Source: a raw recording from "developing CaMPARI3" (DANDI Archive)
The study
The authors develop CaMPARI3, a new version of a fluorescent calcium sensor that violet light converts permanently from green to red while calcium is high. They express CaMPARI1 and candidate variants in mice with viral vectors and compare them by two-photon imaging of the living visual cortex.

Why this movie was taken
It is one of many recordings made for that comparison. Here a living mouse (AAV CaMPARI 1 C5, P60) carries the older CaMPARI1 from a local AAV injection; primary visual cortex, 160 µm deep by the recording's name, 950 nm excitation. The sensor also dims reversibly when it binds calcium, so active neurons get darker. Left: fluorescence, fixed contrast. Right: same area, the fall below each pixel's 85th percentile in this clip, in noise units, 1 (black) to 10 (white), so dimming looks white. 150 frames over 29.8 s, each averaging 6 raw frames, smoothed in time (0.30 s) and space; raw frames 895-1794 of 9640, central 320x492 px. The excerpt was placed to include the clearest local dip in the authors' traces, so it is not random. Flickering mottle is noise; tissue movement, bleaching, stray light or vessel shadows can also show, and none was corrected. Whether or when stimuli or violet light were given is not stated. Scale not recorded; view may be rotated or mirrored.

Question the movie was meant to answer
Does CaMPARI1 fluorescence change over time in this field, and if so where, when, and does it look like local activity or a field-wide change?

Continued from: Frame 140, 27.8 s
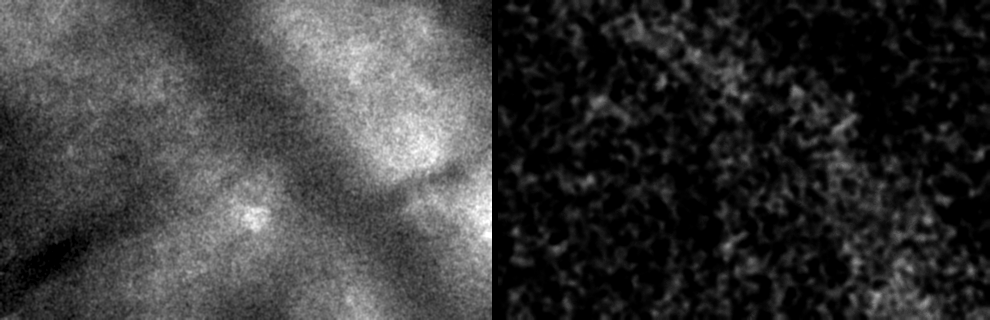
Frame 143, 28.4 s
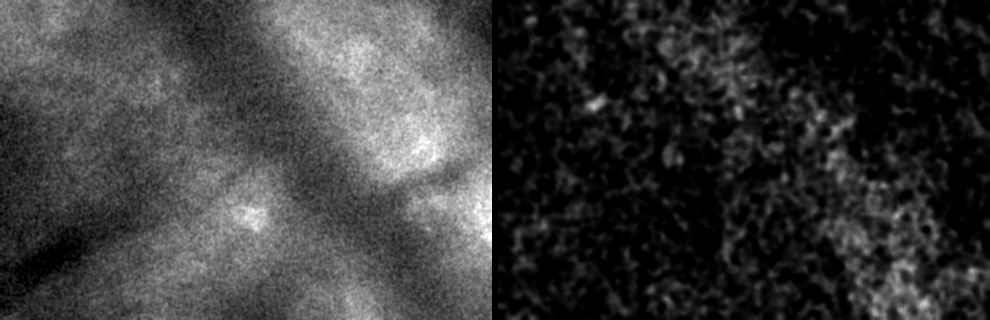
The fifth dimming keeps deepening along the broad dark band, while the rounded cell across it dims again as it did during the fourth. The diffuse signal strengthens steadily to 28.4 s, mainly at the band's lower end and in adjoining tissue below the side branch, while the brightest neuropil stays clean. Because this repeats the fourth dimming's layout, a recurring vessel shadow remains likelier than many neurons firing together.

The patch over the rounded cell tightens in place and is compact by 28.2 s, then holds as its surroundings quieten; the cell is again about 9% dimmer than the tissue around it would predict. Calcium entering this soma could do this, and return to the same cell favours that reading. A fainter, rounded patch appears over the ring-shaped cell by 28.2-28.4 s, still weak. Both cells again dim within an episode of the vessel-like band, so a shared trigger, such as arousal or movement of the animal, or a slight tissue shift, remains possible. The streak at the border barely changes.

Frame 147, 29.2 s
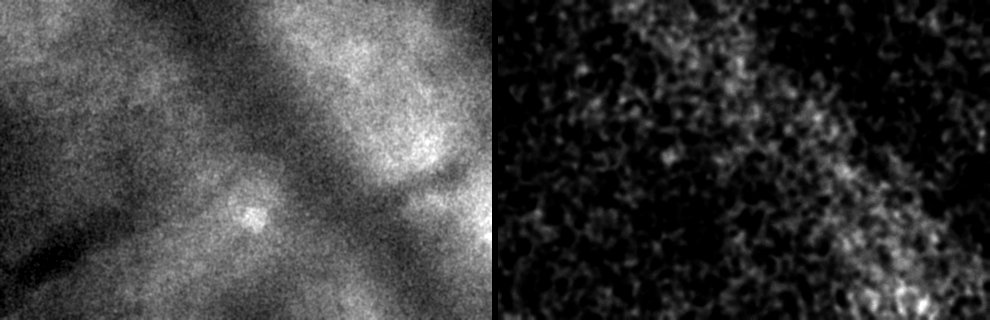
The fifth dimming keeps deepening along the broad dark band, while the two cells across it change in opposite directions. The stripe fills in gradually to 29.2 s along the band and its bright-side border. Its densest part, a cluster at the lower end, becomes most distinct from 28.8 s, and the brightest neuropil stays clean. A widening vessel shadow still fits this layout better than firing. The cluster rises inside the stripe, so it cannot be called an active cell.

The rounded cell, farther from the band, eases from 28.6 s and its patch grows diffuse by 29.0 s, though the cell stays dimmer than its surroundings. The ring-shaped cell, nearer the band, dims further and its patch tightens into a point by 29.2 s. Calcium leaving one soma while entering another could do this. A single shadow or field-wide change could not easily move two nearby cells in opposite directions. A small local tissue shift is not excluded.

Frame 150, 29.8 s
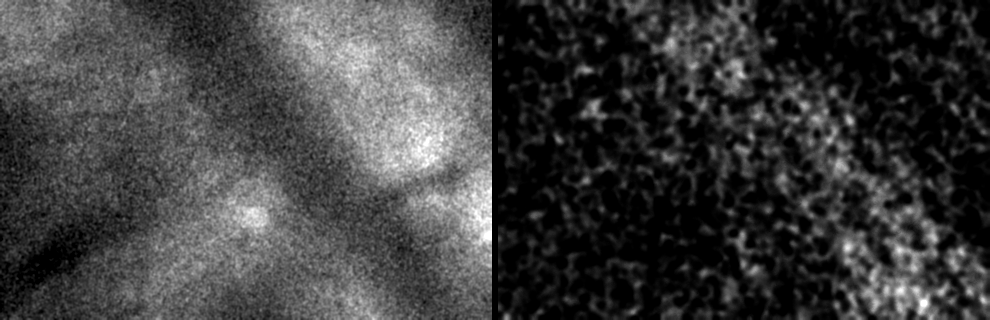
The fifth dimming persists along the broad dark band as the clip ends, so its recovery is not seen. The stripe still follows the band and its bright-side border and is densest at the lower end, while the brightest neuropil stays cleaner. By now the band has lost about 13-14% of its brightness, its deepest fall in the clip. The slightly coarser speckle at 29.6-29.8 s may only reflect less temporal averaging at the clip's end.

The ring-shaped cell across the band stays dim to the end, though its patch loses its compact shape in the coarser speckle. The rounded cell, farther from the band, dims again at 29.6-29.8 s, at the site it used before.

CaMPARI1 fluorescence therefore does change here, mainly in recurring regional episodes centred on a vessel-like band, for which a changing vessel shadow is likelier than firing. Two labelled cells also dim repeatedly on their own sites and are probable but unproven local calcium signals. Synchronous neuropil activity is not excluded.

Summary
Neurons in mouse visual cortex carry CaMPARI1, which dims reversibly as calcium enters during firing and binds its calmodulin domain. Most signal here is diffuse neuropil crossed by dark bands, probably vessels or their shadows, with a few small ring-shaped or rounded cells that show when frames are averaged.

After a shallow dip in the broad band near 1.6 s, a weak dimming filled the band and its borders (about 4.2-7.2 s). Two more, at 8.4-9.8 and 11.2-13.0 s, also involved neuropil below the side branch. The tissue brightened at 14.0-14.4 s, dimmed for 6-7 s until about 21.6 s, brightened again at 23.8-24.4 s, then entered a fifth dimming that was unfinished at 29.8 s. The first four recovered, which argues against bleaching.

Two cells across the band, one ring-shaped and one rounded, dimmed by about 9% relative to their surroundings at about 16-20 s and again after about 27-28 s. A fixed site in the brightest neuropil dimmed at about 7.6-12 s and 20-22 s. The compact bright spot dimmed only marginally, at 1.4-2.4 s.

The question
Yes, fluorescence changes: the map is almost empty at 0.0 and 23.8 s but holds a dense stripe at 18.0 and 29.8 s. The main change is regional, neither cellular nor evenly field-wide. The broad band loses up to about 12-14%, the tissue across it about 4%, and the brightest neuropil 2-3%. The fall is greatest inside the band, where labelled neuropil is probably sparse, and both borders move outward. Sideways tissue movement is less than a tenth of a cell's width, too little to cause this. A vessel that dilates and absorbs more light is therefore likelier than firing; in other work such shadows change even calcium-insensitive GFP under two-photon imaging (PMC12119086). Synchronous neuropil activity is not excluded.

A smaller change does look local. The two cells across the band dim far more than most labelled neighbours, including one nearer the band, and follow partly different time courses. Calcium is a good explanation but remains unproven, because both dim during the regional episodes and depth was not tracked. Permanent conversion cannot be judged here.

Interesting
1. The broad band darkens and widens repeatedly, with bright peaks at about 2.8, 7.6, 10.2, 14.0 and 24.4 s. Changing vessel diameter is likely, but the intervals of about 3-10 s are too irregular to call a rhythm. Confidence is moderate for a vessel, low for its cause. Labelling plasma and measuring vessel diameter would test it.

2. The ring-shaped and rounded cells dim in both of the deepest regional episodes, visible at 18.0 and again at 28.4-29.2 s. Arousal or movement might raise calcium in these neurons and dilate the vessel together. Confidence is moderate for local calcium, low for the link. Imaging with a calcium-insensitive label, tracking depth and recording locomotion and pupil size would test it.

3. The site in the brightest neuropil dims at 7.6-12 s and at 20-22 s, partly out of step with the band. It could be an out-of-focus soma or a cluster of active processes. Confidence is low, because no clear cell outline matches it. A fine depth stack and repeated visual stimuli would test it.

